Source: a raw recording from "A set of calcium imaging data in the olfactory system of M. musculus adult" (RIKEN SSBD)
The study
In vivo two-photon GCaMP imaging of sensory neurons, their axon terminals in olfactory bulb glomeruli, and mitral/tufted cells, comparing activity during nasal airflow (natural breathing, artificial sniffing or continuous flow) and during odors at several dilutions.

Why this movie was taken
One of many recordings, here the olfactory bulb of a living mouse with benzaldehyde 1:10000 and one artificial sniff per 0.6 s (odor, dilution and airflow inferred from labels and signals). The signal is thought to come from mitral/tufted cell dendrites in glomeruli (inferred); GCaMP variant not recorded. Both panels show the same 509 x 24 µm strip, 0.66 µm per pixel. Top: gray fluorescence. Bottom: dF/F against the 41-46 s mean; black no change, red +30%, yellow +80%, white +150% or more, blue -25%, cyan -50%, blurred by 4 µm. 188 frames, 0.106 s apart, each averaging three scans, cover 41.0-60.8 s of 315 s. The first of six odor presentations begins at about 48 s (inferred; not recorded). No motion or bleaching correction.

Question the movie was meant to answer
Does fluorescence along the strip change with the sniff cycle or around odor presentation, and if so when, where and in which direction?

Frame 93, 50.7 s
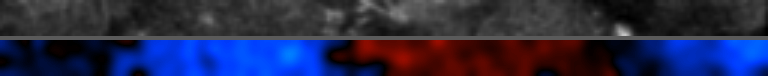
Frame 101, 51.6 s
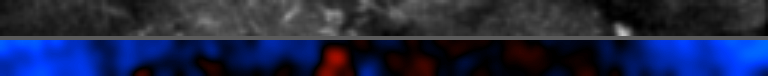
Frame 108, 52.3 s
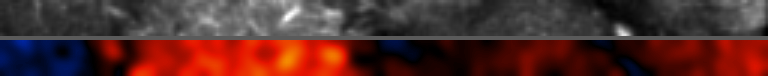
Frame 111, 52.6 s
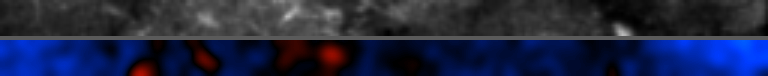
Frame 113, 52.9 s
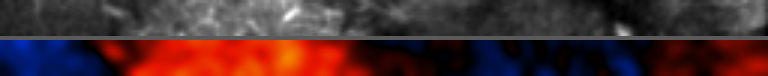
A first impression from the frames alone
Two strongly odor-driven neighbors leave the odor in opposite states: a level shift in one, depression with smaller sniff swings in the other. Seen: both exceed 80% at 49.2 s and both undershoot. By 52.3 to 54.0 s the stretch peaks at 30 to 37% with lows near its mean, while the first end stays about 5 to 25% low, with a sharp border between them. The stretch's swing (about 30 to 37%) stays close to its pre-odor swing (about 29%), so the odor seems to add an offset without much change in sniff gain. The first end is lowered and its swing is reduced until about 55.4 s. Inference: the two could have different mechanisms, such as rebound or lingering drive adding calcium in the stretch, and receptor adaptation or presynaptic inhibition reducing sniff input at the first end. The first end was also driven harder and longer (above 150% at 49.5 and 50.0 s), so response strength may set the later sign. The sister recording shows the overshoot without air pulses.

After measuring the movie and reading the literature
Neighboring smell-map zones diverge after a smell ends
After one strong whiff, probably of benzaldehyde, two neighboring zones of a mouse's smell center first dipped together, then for about three to five seconds one glowed brighter with bigger sniff swings while the other stayed dimmer with smaller ones.

Zones of the olfactory bulb need not return straight to rest after an odor. Here two neighbors strongly excited by what is inferred to be benzaldehyde leave it in different states. The decisive test, repetition over all six presentations, cannot be run: the files hold one presentation per airflow condition.

Near 51 s, first end, stretch and right end all fall below baseline and their sniff swings shrink. They then part. Over five cycles from 52.4 s the first end lies 9.0% below baseline with swing scaled to 0.67; the stretch lies 14.9% above with swing scaled to 1.28. Pre-odor windows of equal length stay within 0.96-1.08 and 0.98-1.04. All 5 bins of the first end and all 10 of the stretch agree with their zone, though bins are not independent. The gray panel gives the same ratios.

The reader is thus right about opposite levels and about smaller swings at the first end, but wrong that the stretch gained level without swing. Nor is there a general rule: the dome's swing rose to 1.54 with level slightly down, and the stretch before it fell to 0.59 with level inside its null. Level and swing move in the same direction in only 2 of 5 main zones.

The right end, strongly driven by each pulse, undershoots and returns to gain 1.03, against altered airflow. Lateral shift is at most 0.2 um; focus drift is untested. The continuous-airflow movie repeats the level split, 1 of 1, but unevenly: stretch +16.4%, first end only -3.0%, while the right end drifted to -1.4%. Swing cannot be tested there.

Averaging and blurring act equally before and after the odor and cannot create opposite signs. Indicator nonlinearity on one shared drive cannot either, but may explain stretch swing: with more background removed, its level (1.25) and swing (1.28) rise almost in proportion. The first end's swing falls more than its level (0.67 against 0.81).

The best reading is a zone-specific aftereffect: shared suppression, then rebound in one and lasting depression in the other. Cause and site are untested. Response strength cannot be judged, since the odor peak is clipped.

The kind of effect is known. PMC13066794 reports mouse mitral/tufted glomeruli passing from odor excitation to later activation or inhibition. What remains possibly new is the opposite change in responses to plain air pulses, seen once. The probable source, Iwata et al. 2017 (cited), could not be read.

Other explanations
1. Reader's two mechanisms (pure offset in the stretch, gain loss at the first end). For: at the first end swing falls more than level (0.67 against 0.91 color, 0.81 gray); in the stretch, gray level 1.25 and gain 1.28 are nearly proportional, so the two zones do not follow one scaling rule. Against: stretch gain is not unchanged (1.28). As stated about 0.15.
2. Indicator operating point or unsubtracted background. For: the near-proportional stretch scaling is what a multiplicative readout would give. Against: a monotonic indicator cannot give opposite signs from one common drive, and the first end and dome (gain 1.54 with a slightly lower level) are not proportional. Below 0.05 for the signs; about 0.5 as a contributor to stretch gain.
3. Response strength sets the later sign. For: first end has the larger odor integral (1.58 against 1.09). Against: the dome (0.47) has almost no level shift, only two zones are strongly driven, and the peaks are clipped. Not testable; about 0.2.
4. Lingering odor excites the stretch alone. For: decay over about 4 s. Against: the stretch falls to -30% first. About 0.15, alone or with inhibition.
5. Motion, focus, bleaching or slow drift. For: z-shift not measurable; the sister movie's right end drifts to -1.4%. Against: lateral shift at most 0.2 um, opposite signs in adjacent zones, right end stable here. About 0.03 for the split; may add to the first end's late residual.
6. Changed airflow or breathing. Against: right-end gain 1.03. About 0.03.

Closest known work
Nearest: PMC13066794 (opened), two-photon GCaMP6f in mouse M/T dendrites by glomerulus. Same: glomerulus-specific OFF activation or inhibition after excitation, lasting seconds; authors suggest release from inhibition. Differs: awake mice, 5 s odor, ON and OFF generally anticorrelated (here the strongly excited stretch becomes positive), and the passages read do not separate sniff swing from level. Left as new: only the opposite change of responses to plain air pulses in two neighbors, n = 1 presentation.
PMC8059884 (opened): glutamate input to M/T dendrites facilitates, adapts or is suppressed, with slow returns, by glomerulus; supports a possible input origin.
PMC4585128 (opened): 30 s odor lowers later M/T glomerular odor responses for minutes, attributed to peripheral adaptation; longer odor, no air-sniff swing.
PMC3610170 (opened): apparent offset responses from sniff bursts in awake mice; disfavored here by the steady right end.
PMC7378796 (opened): sniff-locking without odor; no post-odor gain change in the passages read.
PMC5719977 (opened): my search words matched only its references; cites Patterson, Lagier and Carleton 2013 (PMC3761593, not opened), on odor afterimages, a probable earlier report.
PMC8474650 (abstract only): adaptation within the bulb.

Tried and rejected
A general rule that level and swing move together: rejected, since dome (level -1.9, gain 1.54) and mid (level -0.9, gain 0.59) do not follow it. Ranking by peak odor response: rejected because of clipping. Gray-panel levels (-18.7% and +24.9%) are about 1.7 to 2 times the color values, probably because the contrast floor removes background, so absolute percentages depend on an unknown background; color values are quoted. A first script failed and was rerun. One last search was refused, the limit being reached. Display and processing: each frame averages three scans and color is blurred by 4 um. This could shrink swings and soften borders, but acts equally before and after odor; the gray panel repeats the gains. The 41-46 s baseline excerpt cannot produce a gain ratio. Z-drift is untested.

